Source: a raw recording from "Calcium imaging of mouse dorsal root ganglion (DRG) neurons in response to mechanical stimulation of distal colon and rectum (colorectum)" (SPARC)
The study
The authors remove the mouse colorectum with its spinal nerves and dorsal root ganglia (DRGs) still attached, stimulate the colorectum mechanically and then chemically, and image the ganglia to find which neurons respond and where they lie.

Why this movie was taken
It is one of many routine recordings, not chosen for its content, and may be uneventful. It shows a live ex vivo T13 DRG of mouse 20201008 (saline group; sex and age not given) in widefield. VGLUT2 sensory neurons express GCaMP6f, brighter when calcium rises. From the file name, the stimulus is graded colorectal distension (steps from 15 to 60 mmHg); onset times are not recorded. Only a small share of a ganglion's neurons serve the colon. Left: fluorescence as deposited, reduced in size. Right: same field, aligned, showing each spot's rise over baseline relative to its surroundings (black none, white 6%), lightly smoothed; it hides field-wide changes, and focus shifts, movement or debris can light it up. Rings or crescents during shifts are probably dust. 175 frames, one kept in 7 of 1225, so brief events can be missed. No time stamps (complete recordings last about 30 to 35 s); scale unknown.

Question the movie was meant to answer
Do any neurons in this ganglion change calcium during colorectal distension, and if so which, where and when?

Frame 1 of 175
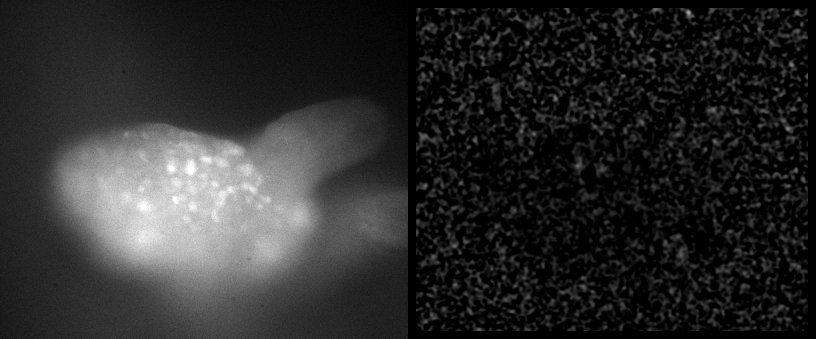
This ganglion houses the cell bodies of T13 sensory neurons, each sending one axon branch to the periphery and one toward the spinal cord through the nerve and root trunks, probably the pale extensions leaving one end. A few of these neurons should reach the colorectum, since in mice the thoracolumbar supply runs largely through the splanchnic nerves. Distension stretches their endings in the gut wall, opens mechanically gated channels and triggers spikes. Spikes invading the soma admit calcium through voltage-gated channels, and GCaMP6f in the VGLUT2 neurons brightens within a fraction of a second, then fades as calcium is pumped out. Graded pressure could separate low-threshold afferents from those needing noxious stretch.

At the start, the ganglion looks quiet. A few dozen somata stand out, clustered near one margin and toward the trunks, while the rest blur into a glow from cells and axons above or below focus. The brightest somata are not necessarily firing: they may carry more indicator, have higher resting calcium, damage or autofluorescence, or simply lie in focus. The rise-over-baseline map shows only grainy noise, with no cell-sized spot, so no neuron is detectably responding yet.

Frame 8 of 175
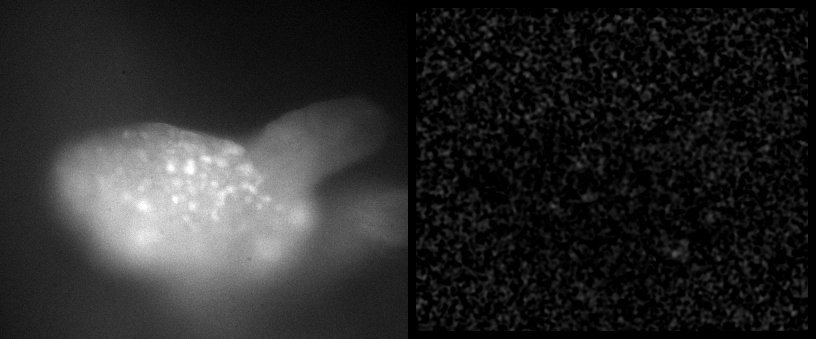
The ganglion stays at rest over this interval, about 1.3 s if the recording is of typical length. No soma shows the rise and slower decay expected when a spike burst loads it with calcium, and the same neurons keep the same relative brightness. The rise-over-baseline map holds only grain, with two faint patches that waver from frame to frame. One lies among the in-focus somata and weakens; the other overlies a blurred bright patch near the trunk end, on the side away from the cluster, and is slightly clearer now. It was already hinted at in the first frame, so it may reflect a deep neuron with slightly raised calcium or a small focus drift, and it does not yet count as a response.

Either distension has not begun, or this pressure has not driven enough spikes in any visible colorectal afferent to lift somatic calcium detectably. Without onset times, the silence says nothing about thresholds.

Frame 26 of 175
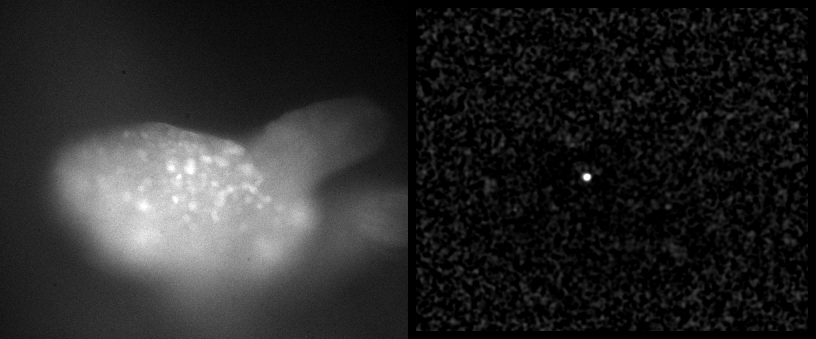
One neuron in the cluster of in-focus somata has begun a calcium response, the first in this ganglion. The soma leaves rest at frames 11 to 12, reaches about 18% above its resting fluorescence by frame 18 and then holds at 18 to 20% through frame 26. Calcium therefore climbs for a little over a second if the recording is of typical length and then levels off, a plateau that the map hides because it saturates at 6%.

A single brief burst would probably have begun to fade, so repeated spiking is likely keeping calcium entry level with clearance. Its neighbours stay flat, which argues against a focus shift or tissue movement and fits one afferent being driven strongly. A slowly adapting colorectal afferent held under stretch would behave this way. In a separate distension recording of this ganglion at another focal plane, a blurred spot at the same soma rises at almost the same frame, which points to a timed stimulus rather than spontaneous firing.

At the ganglion pole away from the trunks, a faint soft patch rises by 1 to 2% around frames 22 to 26. Recordings at the other focal planes show a sharp, active soma there, so this is probably a second neuron, out of focus here and only weakly loaded. The faint patch near the trunk end has not grown, so it is probably not a response.

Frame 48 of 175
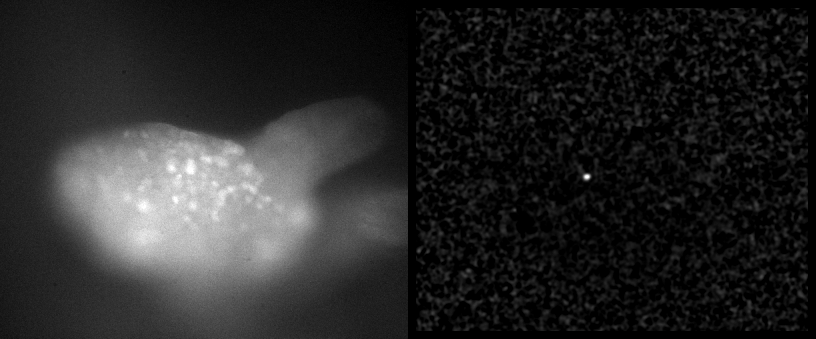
The responding neuron's first sustained discharge ends and a second begins. Its calcium holds near 18% above rest to about frame 36, falls to about 10% at frames 41 to 42, recovers to nearly 15% by 44 and is still raised, less steadily, at 48. A pause in firing lets extrusion and buffering outrun calcium entry, and renewed spikes reload the soma before it has emptied.

The first plateau lasted about 25 frames, or 4 to 5 s if the recording is of typical length. In the same group's lumbosacral preparation each pressure is held for 5 s (PMC6513768), so the dip is probably the gap between two pressure steps. The blurred spot at this soma in another recording of the ganglion also dips and restarts at frames 41 to 43, which supports a timed cause more than adaptation or spontaneous bursting.

The soft far-pole patch has faded by frame 28. Another diffuse patch, nearer the ganglion margin, appears at frames 37 and 41 and is gone by frame 48. It could be a weak transient in a deeper neuron, but its overlap with the dip leaves open a slight focus or tissue shift. No other in-focus soma has joined.

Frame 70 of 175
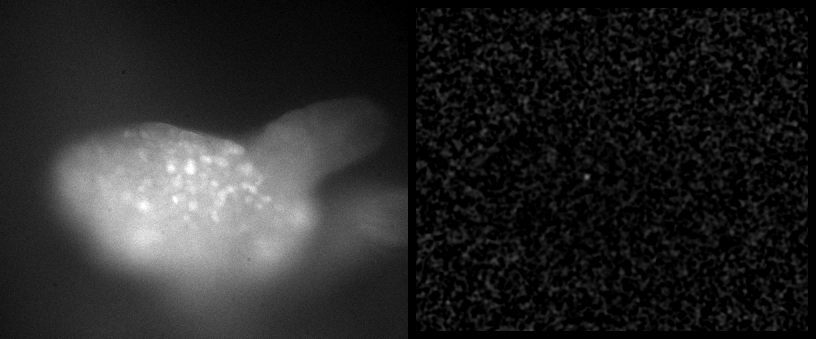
The responding neuron is firing unevenly within its second period of activity, and its calcium is now falling. The soma peaks at 17% above rest at frame 52, then sinks and reloads in small cycles, with lows near 9% at frames 60 and 64 and partial recoveries to 13 to 14% at 62 and 67. At frame 70 it is falling again but still about 9% above rest, so the cell has not emptied.

The reloads come about a second apart if the recording is of typical length, which suggests short bursts separated by brief lulls in which clearance takes over. An adapting stretch-sensitive ending could break up its discharge this way. Gut wall contractions could also pace it, but they are less likely if the bath holds nifedipine to relax the muscle, as in the same group's lumbosacral preparation (PMC6513768).

The far-pole patch returns weakly around frames 48 to 54 and again near 62, as expected if that out-of-focus neuron is driven at the same time. The diffuse patch nearer the margin emerges at frame 52, is clearest at 55 and fades by 66, resembling the earlier one. A deeper neuron firing weakly is plausible, though local movement or dust remains possible.

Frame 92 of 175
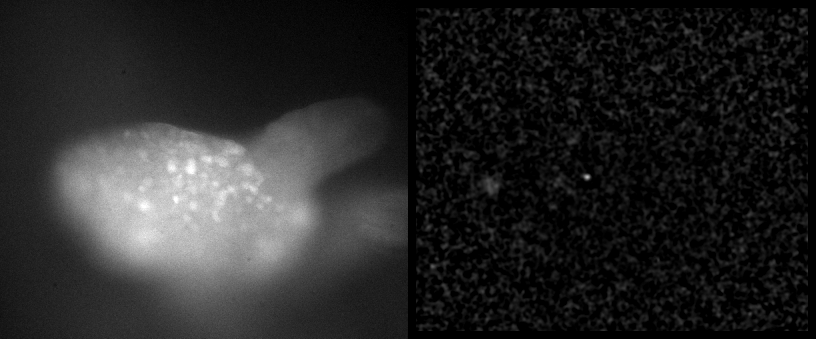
The responding neuron has paused and then started a new bout, so its earlier decline was not a lasting loss of excitability. Calcium sinks to about 5% above its resting level at frame 75, not to full rest, although the soma is lost in the map's baseline. It then reloads to about 13% by frame 80, roughly a second if the recording is of typical length, and stays at 9 to 13% through 92. This plateau is lower than the first, so the neuron is probably firing more slowly.

The blurred spot at this soma in another recording of the ganglion restarts within a frame or two of the same time. A further pressure step therefore explains the new bout better than intrinsic bursting.

Toward the ganglion pole away from the trunks, the soft patch rises again from about frame 76 and reaches 2% by 81 to 92. A sharp soma at the same place in a deeper recording switches on at frame 76 too, so a second, out-of-focus neuron sharing the drive is now likely. A fainter patch beside the sharp cluster appears at 77 and has largely faded by 92. It coincides with a very slight sideways displacement of the tissue, so it may not be a cell.

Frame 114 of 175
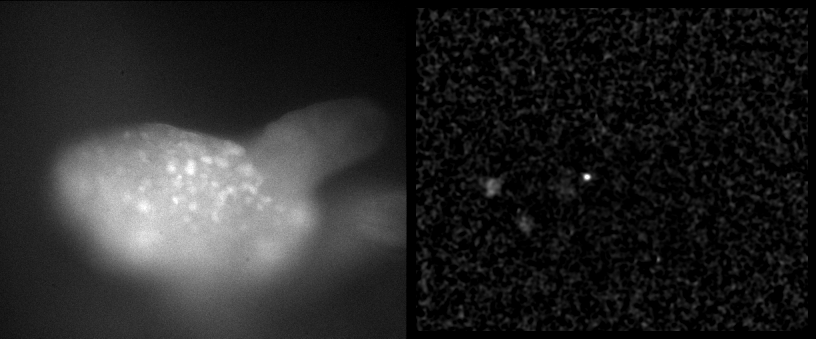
The responding neuron completes another pause and reload. Its calcium stays raised to frame 96, falls through about 9% at 99 to a low of 3 to 5% above rest at 103 to 107, then climbs from 108 to about 14% by 114. Spiking probably stopped or became sparse, but the pause was too short for extrusion to bring the soma back to rest.

The patch near the far pole fades from about frame 94 and returns with the sharp soma at 108 to 110, reaching about 3%, its strongest rise yet. In two other recordings of the ganglion the sharp soma at this place also starts its largest response at frame 107. This makes an out-of-focus neuron driven by the same pressure step the best explanation, although the field also shifts slightly at 109 to 114.

The near-identical restart times across recordings favour stepped distension over rhythmic gut contractions or intrinsic bursting.

A third patch, between that pole and the ganglion's lower-focus body, becomes clear around 100 to 103 while the other two are quiet and persists to 114. Its different timing argues against one common shift. Another deep neuron is possible, though its ring-like look at 103 also suggests dust.

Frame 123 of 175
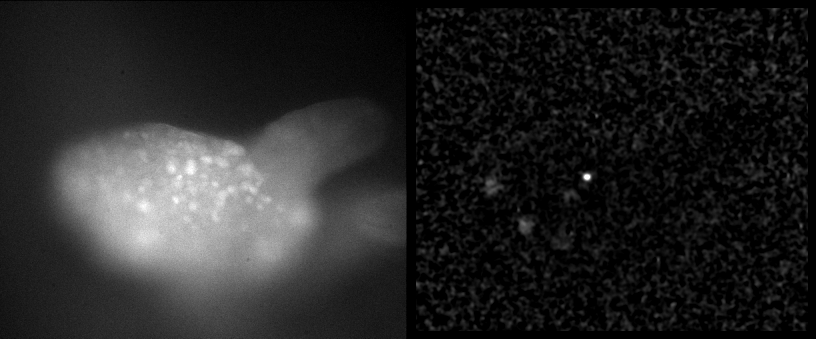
The responding neuron holds its new bout throughout this interval, about 1.7 s if the recording is of typical length. Calcium creeps up from about 14% to 17% above rest between frames 114 and 123, though the saturated map shows only a steady bright soma. Repeated spiking is therefore probably slightly outpacing clearance.

The far-pole patch stays clear to 119, then weakens a little without vanishing. In two other recordings of the ganglion the sharp soma at this place holds its plateau through these frames, so the weakening here need not mean that its firing adapts sooner. A small change in blur over an out-of-focus cell is as likely.

The third patch persists and is slightly clearer at 123, which argues against one uniform focus shift dimming everything, but its ring-like outline returns at 120 and keeps dust a real possibility.

A very faint patch in the out-of-focus body beside it, hinted at from 119, is barely above grain at 123 and does not yet count as recruitment. The other in-focus somata remain flat.

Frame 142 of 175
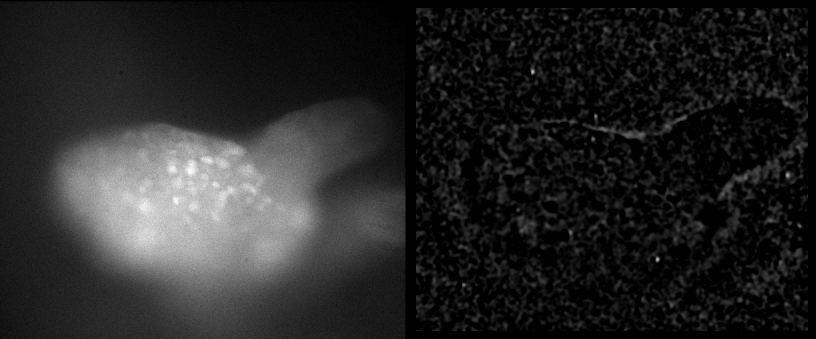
The responding neuron ends its bout. Its calcium peaks at about 19% above rest at frame 125, is still 16% at 133, then falls to 12% at 136, 8% at 139 and 6% at 142. Spiking probably stopped or slowed sharply near frame 134, and pumps and buffers are clearing the load, but the soma has not yet reached rest even though the map no longer shows it.

The bout lasted about 25 frames, or 4 to 5 s if the recording is of typical length, which fits one pressure step. The blurred spot at this soma and the sharp far-pole soma in other recordings of the ganglion begin to fall at almost the same frame, so release of that step is the likely cause.

The far-pole patch weakens at 127 to 129, returns at 131 to 133 and then fades together with the sharp soma by 141, as expected for a second neuron sharing the stimulus. A patch nearer the margin flickers at 133. The third patch outlasts both and weakens only by 142, so it does not follow them and stays unproven.

The ganglion then moves or shifts focus: thin lines along its margin and the trunk appear at 139 and sharpen by 142. The soma's fall starts earlier, so it is a real decline. The other recordings show no such movement at this time, so bath flow or vibration explains it better than the pressure release itself.

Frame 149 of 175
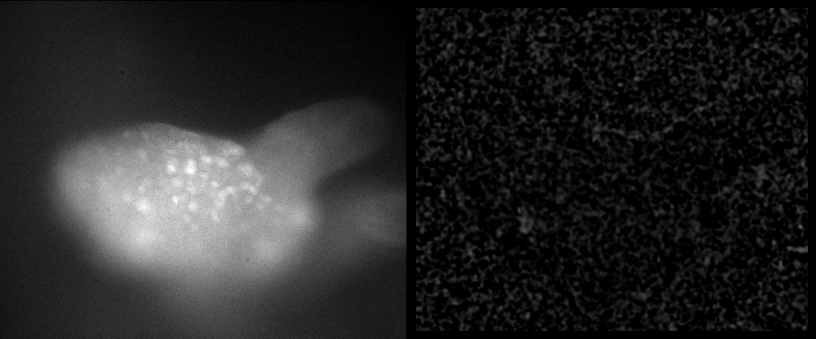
The responding neuron fires no new bout and keeps clearing calcium while the ganglion moves and then settles back. The margin and trunk outlines are strongest at frames 144 to 145, weaken at 147 and are almost gone by 149, so the whole excursion since 139 lasts roughly 1.5 to 2 s if the recording is of typical length. At its peak the ganglion's fine detail blurs and many in-focus somata turn dark with pale rims, which fits a slight focus change better than many neurons losing calcium together.

The soma drifts down from about 5% to 3 or 4% above rest by 148 and 149, when the tissue is nearly back in place. That slow tail supports a true end to the last bout and suggests that the final part of the load is removed slowly or that occasional spikes still add to it.

Other recordings of this ganglion show the same end of firing without the movement. Vibration or bath flow is therefore a better explanation for it than a pull through the attached nerve at pressure release.

The third patch remains faintly visible at 149. The shift therefore did not create it, but a deep neuron and dust both remain possible. No new neuron has joined.

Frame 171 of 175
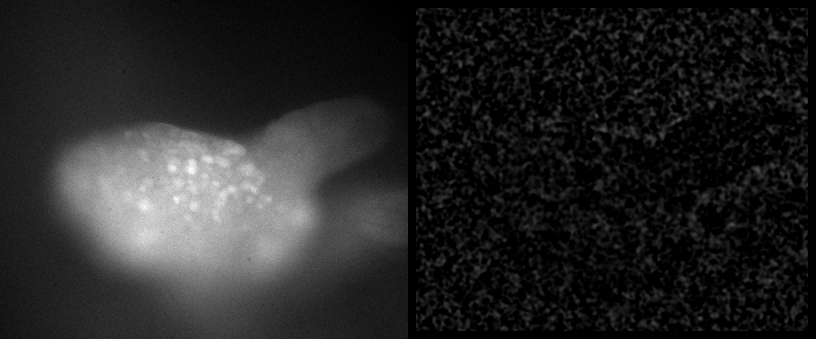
The responding neuron fires no further bout, and its calcium finally settles. The soma slips from about 3% above its resting level at frame 150 to 1 or 2% from 160 onward. It has now gone 7 s or so without a reload if the recording is of typical length, far longer than either earlier pause. This looks less like another gap between bouts and more like loss of the drive itself.

The end of the distension series would do this. The blurred spot at the same soma in another recording of the ganglion also stays silent through these frames, which makes the close of a spontaneous active period unlikely. Isolated spikes too weak to lift somatic calcium could still occur.

The third patch fades gradually, still visible at 156, weak by 160 to 167 and lost in grain at 171. That could be slow calcium clearance in a deep neuron, but dust shifting against the aligned tissue would fade too, so it remains unproven.

Faint, wavering lines along the margin and trunk, clearest at 167, suggest that the ganglion has not settled completely. The other in-focus somata stay flat.

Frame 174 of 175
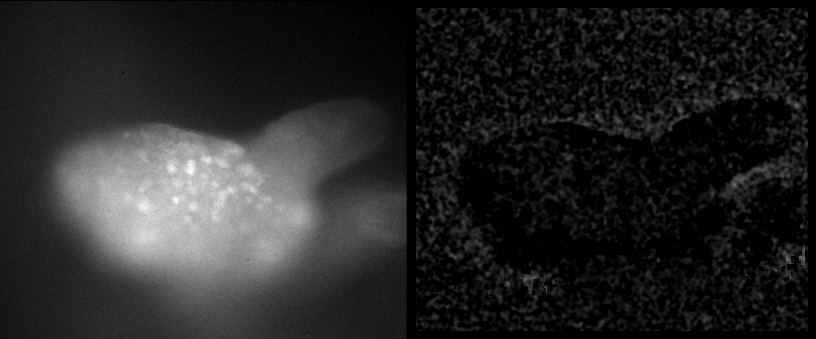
The responding neuron stays silent: its soma remains within 1 or 2% of its resting level through frame 174, roughly 7 to 8 s after its last bout began to fade if the recording is of typical length. No other soma brightens.

At frame 174 the whole ganglion and its trunk darken in the map, while the tissue just outside their edges looks raised. No cell has changed, because the fluorescence of the ganglion and trunk in this frame matches the frame before. The darkening therefore comes from the map's smoothing over neighbouring frames and not from calcium leaving many neurons, nor from a focus or tissue shift.

Overall, one in-focus neuron fired in repeated bouts and then stopped, and an out-of-focus neuron at the far pole probably fired with it. Both keep nearly the same timing in other recordings of this ganglion, so they are probably colorectal afferents driven by the distension steps. The pressure of each step is not recorded, so no firm threshold can be assigned. The other out-of-focus patches remain only candidates.

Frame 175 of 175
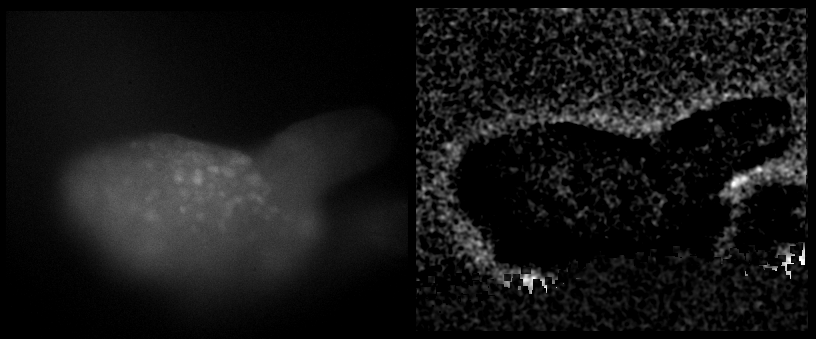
The ganglion's biology cannot be read in this last frame, because the excitation light has probably been cut or reduced as the recording ends. Somata and out-of-focus tissue lose more than half of their signal and the axon trunk about two thirds within one kept frame, about 0.2 s if the recording is of typical length. Resting neurons have little indicator signal to lose that fast, and axons and cell bodies would not clear calcium in step. The same somata remain recognisable, so focus is largely kept.

The ganglion also sits about one soma diameter from its previous position, but blank strips along the image edges suggest an alignment error rather than tissue movement. The raised rim in the map follows the dimming and is not neuronal activity.

The responding neuron shows no new rise, and its silence is secure up to frame 174. It remains the only sharply focused responder, with the far-pole neuron a likely second.

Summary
T13 sensory neurons carry signals from the body, including the colorectum, to the spinal cord. Distension opens mechanically gated channels in their endings, spikes invade the soma, and calcium entry brightens GCaMP6f. Times below assume a recording of 30 to 35 s.

The ganglion was quiet until one in-focus neuron brightened from frame 12 (about 2 s). Its calcium rose four times, starting near frames 12, 43, 76 and 108, about 5.5 to 6.5 s apart. It reached 18 to 20% above rest in the first rise, up to 17% and uneven in the second, 11 to 13% in the third and up to 19% in the fourth. Repeated spiking probably matched or outpaced clearance in each, and clearance won in the pauses. The soma did not return to rest between rises, staying 3 to 6% above it even at its lowest, at frames 75 and 103 to 107.

The last rise ended near frame 134, and calcium then fell slowly, to 6% at 142, about 3% at 149 and 1 to 2% from 160. The ganglion lost focus briefly between 139 and 149. At frame 175 axons and somata dim alike, so the light was probably cut.

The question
Yes: one neuron in the in-focus cluster clearly changed calcium, and a second, out of focus at the pole away from the trunks, probably did. Frame 1 shows no response; frames 48 and 114 show the sharp, cell-sized rise, and frame 114 also the softer far-pole patch. Flat neighbours argue against a focus artefact.

The link to distension is strong but indirect. In a separate distension recording of this ganglion at another focal plane, a blurred spot at the responder's position rises and falls at nearly the same frames. Two other planes show a sharp, active soma at the far-pole position, most strongly in the fourth period. Plateaus of 4 to 5 s with short gaps also fit the 5 s pressure steps published for the same group's lumbosacral preparation (PMC6513768). Spontaneous firing would not be expected to repeat this timing.

Pressures were not recorded with the frames. If they rose in order from 15 mmHg, the sharp responder answered the lowest and is a low-threshold afferent, but this is not proven. The other soft patches, near the margin, beside the responder and in the out-of-focus body, could be deep neurons, dust or slight movement and are not counted. Brief events may have been missed.

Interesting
1. The responder's calcium did not grow from step to step; the first rise was as large as the fourth. If pressure increased each time, the ending may adapt or saturate early. Splanchnic muscular afferents adapt faster than pelvic ones (PMC6288476). The sizes are secure, the reason is a guess. Recorded pressure, a shuffled step order and longer rests would separate adaptation from weak coding of pressure.

2. The far-pole neuron was most active in the fourth period in all three planes, yet its earlier responses varied between recordings. It could favour high pressure, with its low-pressure drive changing between trials. Confidence that it is a cell is fairly high; its class is open. Focusing on it and repeating each pressure singly would test this.

3. Calcium stayed above rest in the pauses and took several seconds to settle after the last bout. Slow clearance or sparse continued spiking could both do this. Full-rate recording would help, because in the same group's preparation single spikes are resolved up to about 4 Hz (PMC6513768).

